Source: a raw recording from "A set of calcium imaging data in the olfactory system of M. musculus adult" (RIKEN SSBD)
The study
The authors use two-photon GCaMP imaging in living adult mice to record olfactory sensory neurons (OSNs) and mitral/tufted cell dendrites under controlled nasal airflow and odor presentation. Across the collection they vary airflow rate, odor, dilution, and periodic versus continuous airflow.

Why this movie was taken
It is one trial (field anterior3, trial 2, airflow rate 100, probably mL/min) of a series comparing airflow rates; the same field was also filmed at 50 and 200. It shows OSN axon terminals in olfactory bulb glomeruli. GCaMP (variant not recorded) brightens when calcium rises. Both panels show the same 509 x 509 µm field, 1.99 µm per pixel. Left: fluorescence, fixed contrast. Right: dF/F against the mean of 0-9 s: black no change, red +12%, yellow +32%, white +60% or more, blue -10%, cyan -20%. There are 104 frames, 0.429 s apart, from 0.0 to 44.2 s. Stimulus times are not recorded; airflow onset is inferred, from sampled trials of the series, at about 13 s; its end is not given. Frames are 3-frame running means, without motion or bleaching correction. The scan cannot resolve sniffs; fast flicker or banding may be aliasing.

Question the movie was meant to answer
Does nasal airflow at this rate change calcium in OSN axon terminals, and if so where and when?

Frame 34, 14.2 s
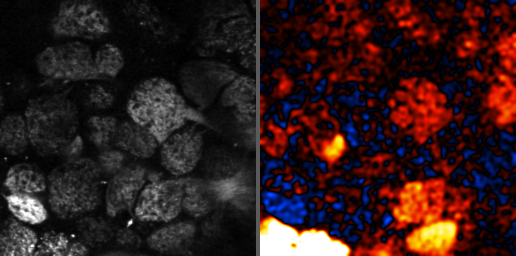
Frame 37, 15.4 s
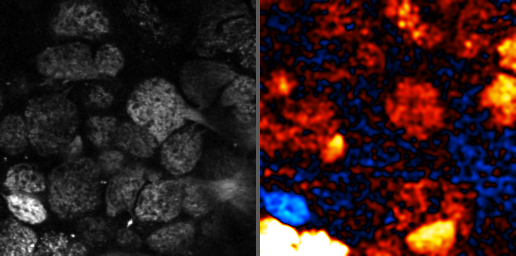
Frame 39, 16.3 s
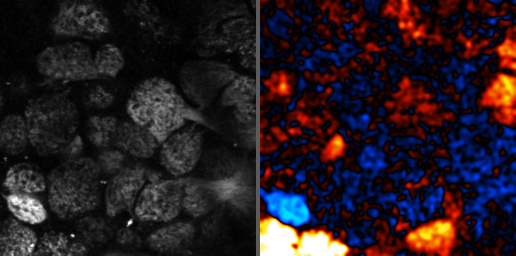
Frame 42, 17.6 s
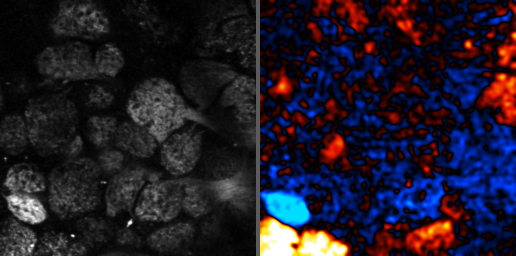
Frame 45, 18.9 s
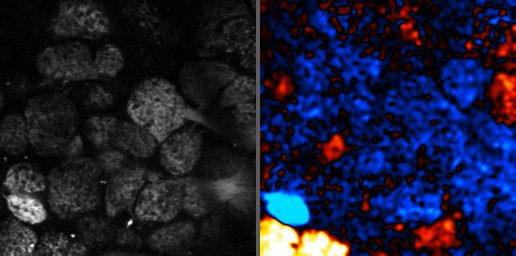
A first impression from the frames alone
Suppression of one glomerulus deepens while its excited neighbours are already relaxing. Seen: this glomerulus dips at 14.2 s, reaches about -20% at 17.6 s and about -30% in raw fluorescence at 23.6 s, then starts recovering as the excited glomeruli turn down. The loss stays within its outline. The corner pair peaks at 14.6 s and halves by 17 s, so the suppression does not follow neighbour activity in simple proportion. Inference: tonic firing stops in the nose and terminal calcium then drains slowly, or a slow presynaptic inhibition (GABA-B or D2) accumulates. Either implies that part of the resting brightness was calcium-dependent. Airflow lowering a channel's input, rather than only raising it, is the most unusual result here.

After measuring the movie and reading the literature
Airflow dims one smell-input glomerulus, graded by rate
In three of three trials in one mouse field, the smell-input cluster that was brightest at rest slowly dimmed by a fifth to a third during nasal airflow and recovered afterwards, with deeper dimming in the trials at higher airflow rates.

What is untested comes first: no calcium-insensitive label, axial stack, nose recording, receptor block or zero-airflow trial is available, so neither cause nor site of the dimming can be shown.

What is seen is solid but narrow: one glomerulus, in 3 of 3 trials. In the main trial the brightest resting glomerulus falls 5% by 14.2 s, 20% by 17 s and 28% by 23.6 s (30% in unclipped pixels) and is nearly back by 40 s. Baseline variation is about 1%. All unclipped pixels inside the outline dim while the internal texture is kept; a whole-pixel shift would change the signal by under 4%, and texture elsewhere gives no sign of defocus. Three-frame averaging can blur onset by about half a second but cannot make a ten-second dip; gamma and clipping compress it; the right panel reaches its cyan limit, so depth was taken from the left. A field-wide drop of a few percent in this trial only may add slightly.

The minimum is -20, -28 and -35% at rates 50, 100 and 200. With one trial per rate this is an ordering, not a proven dose relation, and a second, biphasic glomerulus shows the opposite trend in its late phase.

The first reader is right that suppression deepens while excited neighbours relax, but this is not paradoxical. The corner neighbours lose 40-60% of their peak by 17 s and then hold a plateau to about 23 s; the dip reverses within about a second of its end. A sustained airflow step smoothed over about 4 s explains 96% of the variance across the three trials when gain is free at each rate.

The site stays open. No initial rise is visible in this glomerulus, which suits reduced drive from the nose. However, smoothed neighbour activity with one gain for all trials explains 85-87%, level with a one-gain step (86%), and a square-root version of one neighbour reaches 94%. Presynaptic inhibition in the bulb therefore remains a serious rival, though it must be selective, because another adjacent glomerulus brightens at 200. Mechanical suppression also cannot be told from removal of an ambient ligand.

The source paper could not be read and may plot this. The nearest opened work reports air-linked falls in glutamate input (PMC8059884) and in output cells (PMC6597857). What is left is a sustained, rate-ordered fall in OSN terminals of one glomerulus: a new case of a known kind.

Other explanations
1) Lateral presynaptic (GABA-B/D2) inhibition driven by excited glomeruli, ~30%. FOR: with one shared gain and tau across all 3 trials, low-pass-filtered neighbour signals reach R2 0.87 (corner1), 0.85 (corner2) and 0.87 (pooled), slightly above or level with a shared-gain airflow step (0.86); the square root of corner2 reaches 0.943, close to the free-gain step's 0.964. That transform was picked among several, and corner activity also tracks airflow, so it does not prove causation. AGAINST: with free gains the linear neighbour models (0.91-0.92) do worse than the step (0.96); the immediate neighbour above rises ~10% at 200 and the (192,75) neighbour is flat, so inhibition would have to be selective. Not excluded.
2) Own-glomerulus presynaptic inhibition, ~5%: no initial rise was seen at any rate in 3-frame means; a briefer one could be hidden.
3) Removal of an ambient or nasal ligand, or an inhibitory trace in the air stream: same prediction as mechanical suppression, inseparable here.
4) Axial motion, focus or haemodynamics, ~5-10%. FOR: in trial 100, 19 of 23 regions were at or below zero, mostly -2 to -10%, and the ring beside the glomerulus fell 19%, so a few percent of the dip may be field-wide. AGAINST: that shift is absent at 50 and 200, where most regions are flat or positive; texture contrast is stable; the dip is far larger.
5) Clipping reduces the dip (unclipped -30% versus -28%). Rejected as the cause.
6) Bleaching: rejected by recovery.

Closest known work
Nearest opened: PMC8059884 (passages). Inhalation occasionally lowers glutamate input to mitral/tufted tufts, which the authors attribute likely to clean air entering the nose; for suppression they list OSN adaptation, receptor-level inhibition and reduced ET drive. Same: air-linked fall in glomerular input. Differs: postsynaptic glutamate sensor, single inhalations, no flow-rate series. Left as new: a sustained fall seen in the OSN terminals themselves, ordered by rate, in one glomerulus.
PMC6597857 (opened, passages): clean-air inhalation suppresses 21/231 superficial tufted and 2/89 mitral cells. Output neurons, not OSNs.
PMC7335155 (opened, passages): odour antagonism in OSN terminals and somata; GABA-B/D2 raised as the alternative for terminals. Odour mixtures, not airflow.
PMC13116878 (opened, passages): stable glomerulus-specific basal activity, partly OSN spiking; cites airflow responses in ~50% of OSN glomeruli. No sustained airflow suppression in the passages read.
PMC8578712 (opened, passages): GABA-B presynaptic inhibition, tonic and evoked, sets OSN input gain; supports the rival's plausibility.
PMC7378796 (opened, passages): OSN input locks to sniffing.
Inagaki et al. 2020 Cell Rep, on inhibition of mouse OSNs in vivo (not opened; title): likely the closest known kind.

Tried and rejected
Rejected or weakened: in-plane drift, clipping, bleaching; focus change, by texture contrast. A fast-plus-ramp onset was not separable from a single exponential at 50 and 100.
Measurements that do not favour my reading: neighbour-driven models nearly match the step; tau is shorter at 50 than at 100 and 200; mild field-wide dip at 100 only; fixed spots are mixed: the largest changed +1, -1.5, -2%, a second +2, -3, -4%, but two small ones changed +4, +8, -15% and +8, -7.5, -6% (rates 50, 100, 200), so small spots are poor references; the outline above half-brightness is stable at 50 and 100 (755-785 px) but grows from 759 to 840-904 px during flow at 200, perhaps because the threshold falls towards bright neighbours or from slight movement, untested.
Other glomeruli: one at x~158, y~205 first rises +22 to +38% and is then about -17% at 50, -10 to -12% at 100, +9 to +14% at 200: a lead that contradicts a simple 'more flow, more suppression' rule. Resting brightness does not set the sign: the bright neighbour above falls ~11% at 100, rises ~10% at 200. A check was refused (no searches left).

